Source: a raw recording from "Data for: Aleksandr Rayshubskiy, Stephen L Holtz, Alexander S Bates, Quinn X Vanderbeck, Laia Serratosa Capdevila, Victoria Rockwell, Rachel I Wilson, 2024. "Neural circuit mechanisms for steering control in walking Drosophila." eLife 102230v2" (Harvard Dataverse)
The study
The deposit holds 177 two-photon trials of the central complex in living Drosophila, inferred to be tethered on a ball, from four experimental and four control flies. Labels suggest that puffs (presumably ATP) were meant to activate P-EN1 neurons through the ATP-gated channel P2X2 while E-PG compass neurons were imaged.

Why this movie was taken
It is one control trial of many. The inferred genotype has GCaMP6f in E-PG neurons (60D05) and a P2X2 transgene with no P-EN1 driver. Top: green is channel 1 (inferred GCaMP6f), magenta the red detector (source unknown). Bottom: green dF/F of the same field, black-red-yellow-white for 0 to 1.2; F is each pixel's 20th percentile. There are 250 frames, 0.242 s each (60.5 s), each the mean of 3 volumes of 16 planes, so depths overlap. Inferred puffs: 3.2, 9.1, 12.6, 19.6, 25.8, 32.0, 38.0, 44.3, 50.5 and 58.6 s; substance, dose and site are not recorded. The neuropil is not named; scale and orientation are unknown. Smoothed, no motion correction: brain movement can change dF/F, and mottling in dim recordings is mostly noise. Walking is not shown.

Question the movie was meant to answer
Does the green signal change over the trial, where, and does any change relate to the puff times in a fly without the P-EN1 driver?

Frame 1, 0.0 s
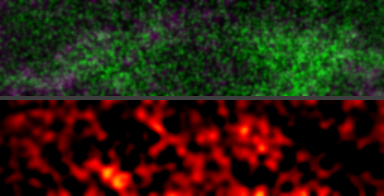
E-PG neurons are the fly's heading compass. In other work, their dendrites tile the ellipsoid body and their axons reach the protocerebral bridge, and recurrent excitation with broad inhibition holds one bump of activity there. P-EN1 neurons, which carry turning signals, return a shifted copy of that bump to the E-PGs and so rotate it as the fly turns [PMC5440168]. Driving P-EN1 with ATP through P2X2 should therefore push the compass. This fly lacks the P-EN1 driver, so it tests what a puff does without that route: leaky P2X2 expression, native ATP receptors, mechanical disturbance, or spontaneous turning.

Before the first inferred puff, E-PG processes show GCaMP6f in two broad patches, one much brighter, separated by a dimmer stretch. These could be parts of one neuropil or its two sides; the overlapping depths hide individual glomeruli or wedges. Much of the brighter patch has almost no dF/F, so its brightness is mainly baseline. In another trial of this fly the other patch has the brighter baseline, so steady calcium is a likelier cause than denser arbors or more indicator. The strongest dF/F is a small focus at the lower edge of the dimmer patch, with weaker spots beside the brighter one. Either could be local E-PG calcium, but with scattered mottling of similar size, no clear compass bump can be identified yet.

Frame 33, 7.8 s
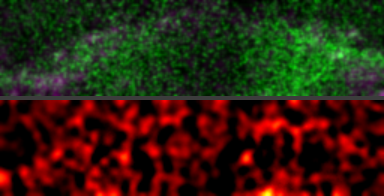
The E-PG population shows no clear response to the first inferred puff at 3.2 s. About 0.7 s later, when a strong GCaMP6f response should still be visible, dF/F is sparse over the brighter patch and only modest at the inner side of the dimmer one. Neither patch then rises steadily; the lower edge of the brighter patch gains about 20% at 7.0-7.5 s, almost 4 s after the puff, and by 7.8 s the mottling is again widespread. That is expected if P2X2 is not substantially expressed without its driver, but a single puff cannot exclude a small or very brief effect.

The clearest changes came before the puff: dF/F was stronger in the brighter patch at 0.7-1.2 s, then in the dimmer one at 2.7 s. E-PG activity may have shifted spontaneously, as when a fly turns, but foci flicker this much throughout, so this is not a tracked bump. The early focus in the dimmer patch was gone by 1.2 s, making noise or brief calcium likelier than a stable bump. The unequal baseline persists. Since the inequality differs between trials of this fly, it probably reflects sustained calcium more than fixed arbor density or indicator level.

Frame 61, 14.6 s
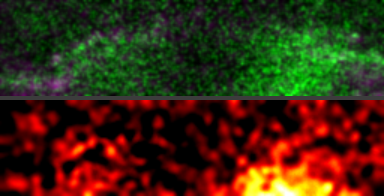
A large group of E-PG processes now raises its calcium together, the first coherent event in this trial, and the activity arrives from one side. At 13.8-14.1 s GCaMP6f is clearly up, by about 30-60%, along the lower border beneath the dim stretch, while the core of the brighter patch is still quiet. It reaches that patch's inner lower part at 14.3 s, and by 14.6 s a continuous area of its lower edge is about 60-70% above baseline, in the raw signal too. Such an advance through neighbouring processes is what a moving compass bump would produce. The dimmer patch gains only modest foci.

The 9.1 s puff has no comparable sequel. The rise follows the 12.6 s puff, but the first clear signal comes about 1.2 s later and the strong one 2 s later. In a fly of this study with P2X2 in P-EN1 neurons, E-PG calcium jumps within about 0.5 s, so ATP gating should show sooner unless ATP arrived slowly. More likely, the bump moved as the fly turned, spontaneously or startled by the puff; without walking data this is a guess. Aligning the frames on the red landmarks leaves the rise unchanged, so sideways movement does not explain it, though a depth shift remains possible.

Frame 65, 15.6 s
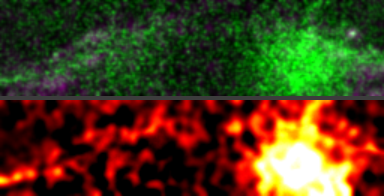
The E-PG calcium rise is still growing and now fills much of the brighter patch. It pauses until about 15.1 s, spreading thinly away from the lower edge, then climbs quickly. By 15.6 s its core has reached the top of the dF/F scale, at about twice the baseline fluorescence in the raw GCaMP6f signal. Signal beneath the dim stretch and on the inner flank fades as the core strengthens farther out: since 14.6 s the centre of activity along the lower border has moved outward by about a third of the patch's width. This continues the earlier advance, as expected of a bump sliding through neighbouring E-PGs.

GCaMP6f responds within a few hundred milliseconds, so a rise still climbing 3 s after the last puff, with none since, needs continuing input. Recurrent excitation in the compass could supply it, which fits a bump better than brief ATP gating.

The dimmer patch shows no matching rise. In other work, E-PG bumps appear in both halves of the protocerebral bridge [PMC5440168], so this one-sidedness favours parts of one neuropil, perhaps the ellipsoid body. The strand brightening above the core is probably an E-PG neurite, since the average of the whole recording shows a continuous process there.

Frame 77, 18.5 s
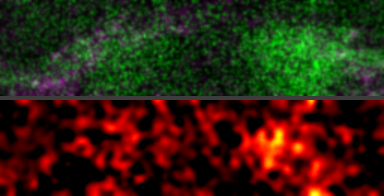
The E-PG processes in the brighter patch are losing their raised calcium, so this was a transient of a few seconds. The response remains strong at 16.0 s, falls quickly to moderate levels by 17.5 s, then fades unevenly to patchy foci by 18.5 s. Pumps and exchangers probably clear the calcium once input weakens. A fall lasting over a second is slow for GCaMP6f, so firing probably tapered instead of stopping abruptly.

Activity spreads toward the inner flank at 16.5-17.0 s, but no matching rise crosses the dim stretch or fills the dimmer patch. This weakens the idea of a bump rotating through one fully visible ellipsoid body. The bump may have shrunk or moved out of view, or these neurons may have been briefly excited another way.

The thin strand above the patch also brightens in raw GCaMP6f around 16.0 s, making an active E-PG neurite likelier, though movement remains possible. No puff falls in this interval, so the decline needs no puff trigger.

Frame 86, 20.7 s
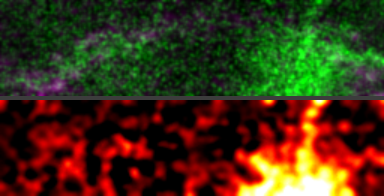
The same E-PG processes raise their calcium again, and the rise starts before the inferred 19.6 s puff. The brighter patch is patchy at 18.5 s, but dF/F is already strong across it at 19.0 s and stays high through 19.4 s, so the puff cannot have started this unless its inferred time is late. By 19.9 s the signal jumps towards the top of the scale, and it is broader still by 20.4 s. The puff could have boosted it, but ongoing recurrent excitation could do the same. By 20.7 s the strongest calcium lies along the lower edge, while the upper inner part has faded, so activity may be shifting partly out of view.

The strand above now joins the core as a continuous line, in raw GCaMP6f too, strengthening the case for an active E-PG neurite. The dimmer patch only flickers. The decline at 18.5 s was therefore a brief lull: this population switches on repeatedly, probably as the compass bump returns, though without walking data that remains a guess.

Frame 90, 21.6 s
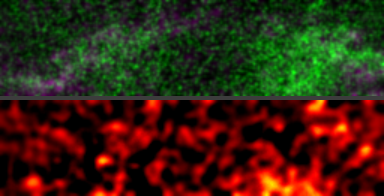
The E-PG processes in the brighter patch lose their raised calcium for a second time, faster than in the first decline. The core along the lower edge is at the top of the dF/F scale at 20.7 s, has narrowed by 20.9 s and is moderate by 21.1 s, leaving only a weaker remnant at 21.6 s; raw GCaMP6f dims too. A fall this quick approaches the indicator's own decay, so firing probably dropped sharply, perhaps as inhibition or a moving bump ended the recurrent drive.

The upper middle of the patch empties first. The inner lower border, including the part beneath the dim stretch, keeps roughly 50% dF/F to 21.1 s while the core falls by half, so the centre of activity shifts slightly inward, as if a bump were leaving along that border. A modest band also persists from the strand along the outer flank between 20.9 and 21.4 s, so the shift is not clean. The strand breaks into spots as the core fades, as expected if they belong to the same active neurons.

The dimmer patch only flickers, so no visible handover occurs. No puff falls here.

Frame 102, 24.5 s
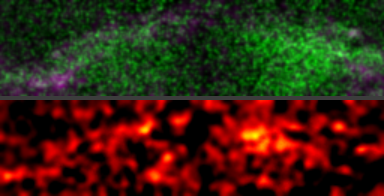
The E-PG processes along the lower edge of the brighter patch raise their calcium a third time, well between the 19.6 and 25.8 s puffs. The remnant left at 21.6 s broadens by 22.6 s and peaks near the top of the dF/F scale around 22.8-23.1 s, with raw GCaMP6f brightening too and a spot lighting up on the strand above. This favours ongoing compass activity, probably recurrent excitation, over puff-locked gating.

Most of that calcium is gone by 23.6 s, leaving a thin edge that vanishes by 24.1 s. So quick a fall implies that firing dropped abruptly, or that the active processes left the imaged depth or field.

A weaker rise then builds in the upper inner part of the same patch, reaching about 40% above baseline at 24.5 s as the lower edge goes dark, as if a bump had moved inward. It survives alignment of the frames on the red landmarks, so sideways brain movement does not account for it. The dimmer patch's upper margin gains little beyond its usual flicker, so no handover to that patch is seen.

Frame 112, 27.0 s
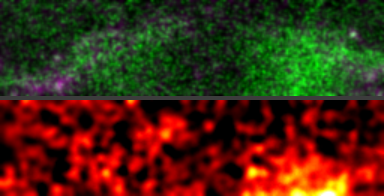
The E-PG processes along the lower edge of the brighter patch raise their calcium a fourth time, now after a puff. They are quiet at 25.8 s, when the puff is inferred, and still at 26.2 s; a few foci appear at 26.5 s. By 27.0 s dF/F fills a broad band, topping the scale at the field border, and raw GCaMP6f brightens there too. The active arbor probably continues beyond the field.

A delay of roughly 0.7-1.2 s is somewhat late for direct gating, though slow ATP delivery or a turn startled by the puff could fit. The same processes also rose without a puff at 23.1 s, so chance timing of spontaneous compass activity remains plausible. The red-detector landmarks sit only marginally lower at 27.0 s, and the band remains after aligning on them.

The upper inner rise of 24.5 s lasts to 24.8 s, dips at 25.0 s and returns at 25.3-25.5 s. By 25.8 s weak signal lies still farther inward, over the top of the dim stretch. This modestly supports a small bump drifting inward before the puff, although the last step is barely above noise.

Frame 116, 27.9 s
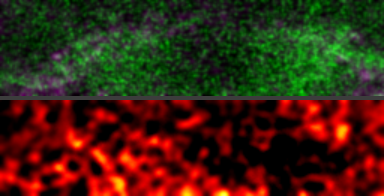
E-PG activity now leaves the brighter patch along the lower border, toward the dimmer one. The fourth calcium rise holds for only about half a second: dF/F along the lower edge is fullest between 27.2 and 27.5 s, near 70%, is about 40% at 27.7 s and is nearly absent by 27.9 s, as raw GCaMP6f dims. As it falls, GCaMP6f beneath the dim stretch rises to about 60% at 27.7-27.9 s, and the lower border of the dimmer patch reaches 30-45%, several times the frame-to-frame noise.

One group of processes falling as its neighbours rise fits a compass bump sliding along the array, with broad inhibition probably silencing the E-PGs left behind. The fall within two frames is about as fast as the indicator can decay, so firing there must have dropped abruptly. The red-detector landmarks shift by no more than about a pixel and their brightness stays within its usual flicker, so brain movement is an unlikely cause, although a small depth change cannot be excluded. No puff falls here, and the last came about 2 s earlier, so the handover was not directly puff-triggered.

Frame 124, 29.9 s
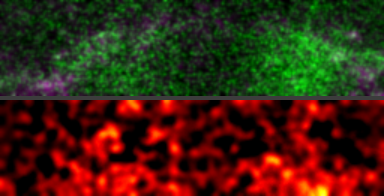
The E-PG activity stays on the dimmer side for about a second, then reappears in the brighter patch. While the brighter patch falls to its lowest calcium, with almost no dF/F in its core from 28.2 to 28.9 s, GCaMP6f beneath the dim stretch and along the lower border of the dimmer patch stays about 40-60% above baseline until 28.7 s, near the top of the scale in places. Moderate signal then appears higher in the dimmer patch, most clearly at 28.9 s, and fades from about 29.2 s.

The brighter patch regains calcium along its lower edge by 29.6 s, and its raw GCaMP6f brightens, as the dimmer patch turns patchy. Such opposite changes fit a compass bump, with broad inhibition silencing the losing group, perhaps as the fly turned out and back. The outward passage was continuous along the lower border, but no continuous return crossing is visible, so the bump may have come back below the field. The red signal stays within its usual range on both sides, which gives no support to a tilt in depth. The new rise comes 3.8 s after the last puff, again favouring ongoing circuit activity.

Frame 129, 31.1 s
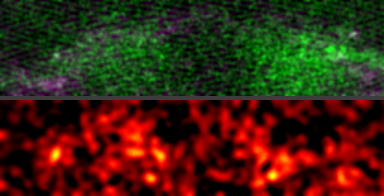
The E-PG processes along the lower edge of the brighter patch complete another brief calcium rise, again without a puff. The rise that began by 29.6 s is broadest at 30.4 s, about 50% above baseline, with raw GCaMP6f brightening at the border. By 30.6 s it has narrowed to a focus near the top of the dF/F scale, and by 30.9 s it is gone. Losing that focus in one frame is faster than calcium clearance and indicator decay would usually allow. The red landmarks neither move nor dim at that moment, so there is no sign of the arbor leaving the focus; it may have gone beyond the nearby field border, or frame-to-frame noise may sharpen the fall.

The dimmer patch does not clearly take over at 30.9 s, when its foci stay within the usual flicker. At 31.1 s both patches show moderate signal together, the dimmer one about two standard deviations above its average, which weakens the opposite changes I described at 29.9 s as evidence for a bump with broad inhibition. Activity more than 4 s after the last puff still points to ongoing circuit drive.

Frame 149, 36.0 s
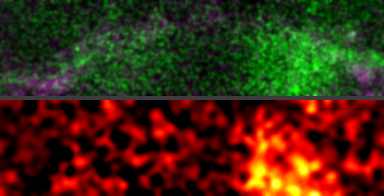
The E-PG processes in the brighter patch launch another large calcium rise, about 4 s after the 32.0 s puff and before the next one. At 32.8 and 33.5 s, when direct gating should show, this patch is mostly quiet. Local signal appears on its inner flank at 34.3 s, briefly beneath the dim stretch at 35.0 s, and along its own lower border by 35.2 s. By 36.0 s strong dF/F fills its inner and lower parts, and raw GCaMP6f brightens too. Such a delay again favours ongoing circuit activity, probably recurrent excitation, and the order of places suggests that activity entered from the inner side, as it did before the first large rise.

The dimmer patch already had moderate dF/F at 31.8 s, before the puff, and kept an upper focus at 32.8 and 33.5 s. It fades as the brighter patch fills, which fits a bump returning from one group to the other and partly revives the opposition idea. The signal beneath the dim stretch lasts only a frame or two, however, so a continuous crossing is not established, and a depth shift remains possible.

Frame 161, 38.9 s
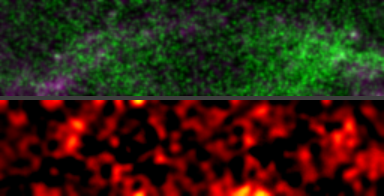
The E-PG processes in the brighter patch complete one of their strongest calcium rises and then lose it, and the 38.0 s puff explains neither the rise nor the start of the fall. GCaMP6f strengthens along the lower edge at 36.4 s and peaks at 36.9 s, when a broad core tops the dF/F scale and the raw signal brightens. The core expands outward from its earlier inner position, as if more neighbouring E-PGs were recruited through recurrent excitation. The strand above brightens too, supporting an active neurite.

Calcium is already lower at 37.4 s, patchy by 37.9 s and mostly gone by 38.4 s. This graded fall suggests that firing tapered, although the puff could have hastened its last step. No excitatory response follows by 38.9 s, which argues against strong, fast ATP gating here.

A bright focus then remains at the patch's inner lower border, with modest foci in the dimmer patch. A bump may be moving inward, but these signals are too small to establish a handover.

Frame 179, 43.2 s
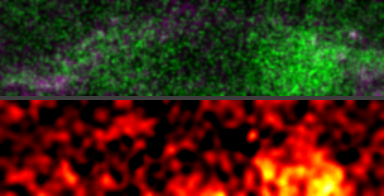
The E-PG processes in the brighter patch complete one modest calcium rise and launch a larger one, neither timed like direct gating by a puff. The focus at the inner lower border at 38.9 s persists there, reaching partly beneath the dim stretch, until about 39.6 s, as an inward-moving bump would. It then fades, and the brighter patch is nearly quiet at 39.8-40.1 s. A separate rise starts across the lower patch at 40.3 s, without a continuous path from that focus, and peaks near 40.8 s at about 40-50% above baseline.

GCaMP6f has largely faded by 41.1 s and is patchy at 41.8 s. Weak signal returns along the lower inner edge at 42.5 s, then strong dF/F fills the lower patch by 43.2 s as raw fluorescence brightens. This comes 5.2 s after the last puff and before the next, so ongoing circuit drive, probably recurrent excitation, is the likelier cause.

The dimmer patch neither takes over during the lull nor empties during the second rise, giving no support for opposition between them. The outer landmark spot barely moves, arguing against large sideways movement, though a depth shift remains possible.

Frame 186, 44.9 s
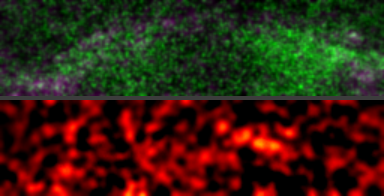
The E-PG processes in the brighter patch reach the peak of this calcium rise and lose most of it before the inferred 44.3 s puff. Around 43.7 s, dF/F in the lower core tops the scale and the raw GCaMP6f brightens there. The strand above joins the core, again fitting neurites of the same active neurons. By 44.2 s only moderate, patchy signal remains, so firing probably dropped sharply without a puff trigger.

No broad excitation follows the puff by 44.9 s, again arguing against strong, fast ATP gating. The patch's upper inner flank brightens at 44.5 s, and a short band about 30% above baseline remains there and at the top of the dim stretch at 44.9 s as the lower core darkens. A similar inward sequence followed the 23.1 s peak, so a small bump may be shifting inward. The band survives alignment on the red landmarks, so sideways movement does not explain it, though it is weak. The dimmer patch shows no sustained takeover.

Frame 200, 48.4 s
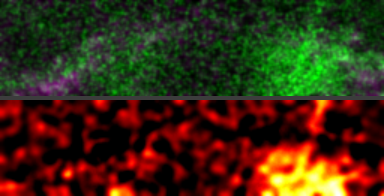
The E-PG processes in the brighter patch fire up strongly again, about 4 s after the 44.3 s puff and well before the next. The build-up is slow, then abrupt: foci appear along the lower border at 45.4 s, weaken at 46.2-46.7 s and return by 47.1 s, but only between 47.9 and 48.4 s does dF/F fill the lower patch to the top of its scale, as raw GCaMP6f brightens. That acceleration would fit recurrent excitation recruiting neighbouring E-PGs. The strand above lights up at the same moment, again as an active neurite should.

The inner band at 44.9 s breaks up and is gone by 46.7 s without a clear crossing. The earlier foci lie mostly beneath the dim stretch, about 40% above baseline at 45.4-46.0 s, so a weak bump may have rested there before the brighter patch lit up, but its path cannot be followed. The dimmer patch is neither silenced nor taking over.

Strong rises have now come 4-5 s after three successive puffs. This is too late for direct gating, and with puffs every 6 s could be chance, but a slow indirect link remains possible.

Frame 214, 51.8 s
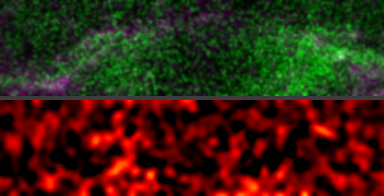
The E-PG processes in the brighter patch step down from their peak, hold moderate calcium for about two seconds, then fall quiet just after the 50.5 s puff. The broad core shrinks by 48.8 s and only moderate dF/F remains at 49.6-50.1 s, so firing probably weakened but continued, perhaps sustained by recurrent excitation.

At 50.5 s the lower border strengthens again and a spot on the strand above lights up. This coincides with the inferred puff, but the patch was already active, so it is weak evidence for a triggered response. By 51.3 s nearly all of it is gone, and raw GCaMP6f is dimmer. The puff could have cut activity short, for instance by startling the fly into a turn, but similar falls occurred without one. Sustained excitation by ATP is not supported.

By 51.8 s modest dF/F appears along the dimmer patch, whose raw signal also brightens slightly. A bump may be arriving there, but the rise is close to flicker and its landmark band looks sharper, so a depth shift could explain it.

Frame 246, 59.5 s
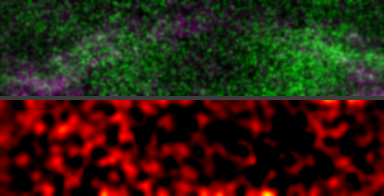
The E-PG processes in the brighter patch become active only briefly, then stay much quieter than before. GCaMP6f tops the dF/F scale along their lower border from 53.0 s and is broadest at 53.2 s, about 2.7 s after the 50.5 s puff, with some raw brightening, but is down to weaker foci by 54.4 s. From about 54.7 to 58.1 s the patch stays near baseline, so the 4-5 s delay I noted after three earlier puffs is not repeated, which weakens the idea of a slow indirect link.

A moderate band at the inner lower border at 58.3 s has faded by 58.6 s, when the next puff is inferred. At 58.8-59.0 s, within about half a second of that puff, the lower edge rises weakly to 30-35% and the strand above brightens for one frame. All of this is gone by 59.5 s. The timing would suit a fast response, but the rise is no larger than unprovoked ones earlier in the trial, such as at 31.8 s, so it is weak evidence for an effect without the P-EN1 driver.

The dimmer patch keeps only modest foci, and its rise at 51.8 s did not build into a bump. Activity may have moved out of view; a depth shift also remains possible.

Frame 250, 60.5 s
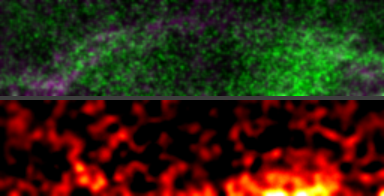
The E-PG processes along the lower edge of the brighter patch become strongly active again as the trial ends, so the quiet spell at 59.5 s was another lull, not a lasting shutdown. Only border foci are present at 59.8 s. They join along the edge by 60.0 s, and by 60.3-60.5 s a broad band tops the dF/F scale, with raw GCaMP6f brightening beneath it. The upper patch stays mostly dark, so the active arbor probably continues below the field, and a slight tissue shift, measurable at 60.3 s, could exaggerate the band.

The clear rise comes about 1.4-1.7 s after the 58.6 s puff, late for direct ATP gating. Delays after earlier puffs varied widely and some rises began before one, so recurring compass activity remains the likelier cause, although a startle-evoked turn is possible.

The dimmer patch shows only foci that change place between frames, with no handover. Unlike the passage along the lower border at 27.5-28.7 s, this rise shows no clear travel, and the recording ends before it declines.

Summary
E-PG neurons encode heading. In other work, recurrent excitation and broad inhibition sustain a bump of E-PG activity, which P-EN1 neurons rotate during turns [PMC5440168]. Without the P-EN1 driver, puffs should not push the bump by that route.

Both E-PG patches mostly flickered until activity entered along the lower border beneath the dim stretch at 13.8 s and moved outward through the brighter patch, peaking at 15.6-15.8 s at about twice baseline. Similar rises peaked near 20.4, 23.0, 27.3, 30.4, 36.9, 43.7, 48.6 and 53.2 s, with one still climbing at 60.5 s; a weaker one came near 40.8 s. Raw GCaMP6f also brightened in the strong rises. Most lasted one to a few seconds, and their declines ranged from gradual to abrupt.

At 27.5-28.7 s activity left the brighter patch along the lower border, passed beneath the dim stretch and reached the dimmer patch, while the brighter one fell silent. The dimmer patch otherwise stayed near flicker, with a modest upper rise at 31.8-33.6 s. These passages fit a compass bump moving through neighbouring E-PGs, partly out of view. A full rotation was not followed, and walking is unknown.

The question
Largely answered for this trial. Green signal clearly changes, mainly in the lower brighter patch, where raw GCaMP6f and dF/F rise together (20.7, 43.2 and 60.5 s). Aligning frames on the red landmarks leaves these changes intact, so sideways movement does not cause them. The dimmer patch changes little.

The changes have no consistent relation to the puffs. Averaged over ten puffs, the brighter patch 0.25-1.5 s later differed from the second before by about -7%, no more than at randomly shifted times, whereas a planted 30% rise would have been detected. Strong dF/F at 19.0 s precedes the 19.6 s puff; the peaks at 23.0 and 43.7 s fall before the next puff. A weak, brief rise did follow the 58.6 s puff within half a second, but equal ones occurred unprovoked. Two more trials of this fly, with 17 puffs, also show no locking. In one driver-carrying fly of the study, E-PG calcium jumped within about 0.5 s of all four puffs. So strong, fast ATP excitation without the driver is unlikely. Small, slow or startle-driven effects remain possible, given inferred puff times, an unrecorded stimulus and possible depth shifts.

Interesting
1. The same E-PG processes are repeatedly active, at irregular intervals of about 3-7 s, and activity sometimes enters or leaves along the lower border (13.8-15.6, 27.5-28.7 s). In two other trials of this fly the other patch is the active one, so the preferred place is not fixed by anatomy or indicator level. A bump hovering around one heading within a trial is the likeliest reading (moderate confidence). Image the whole neuropil with walking recorded, and compare trials without puffs.

2. The strand above the brighter patch lights up with the core in several strong rises, joining it at 20.7 s. The average of the recording shows it as a continuous process, and its signal follows the core better than the tissue beside it does, so it is probably a neurite of the same E-PGs (fairly confident). Sparse single-cell labelling would test this.

3. Activity sometimes collapses within one or two frames (27.9, 30.9 s), yet tapers at 16.0-18.5 and 36.9-38.4 s. The collapse at 27.9 s coincides with a rise next door, as expected if a moving bump brings inhibition with it; slow falls may reflect weakening drive. Confidence is low to moderate, because small depth shifts cannot be excluded, although the red landmarks show none. Faster volumetric imaging with a stable red reference, then silencing of inhibitory ring neurons, could separate these.

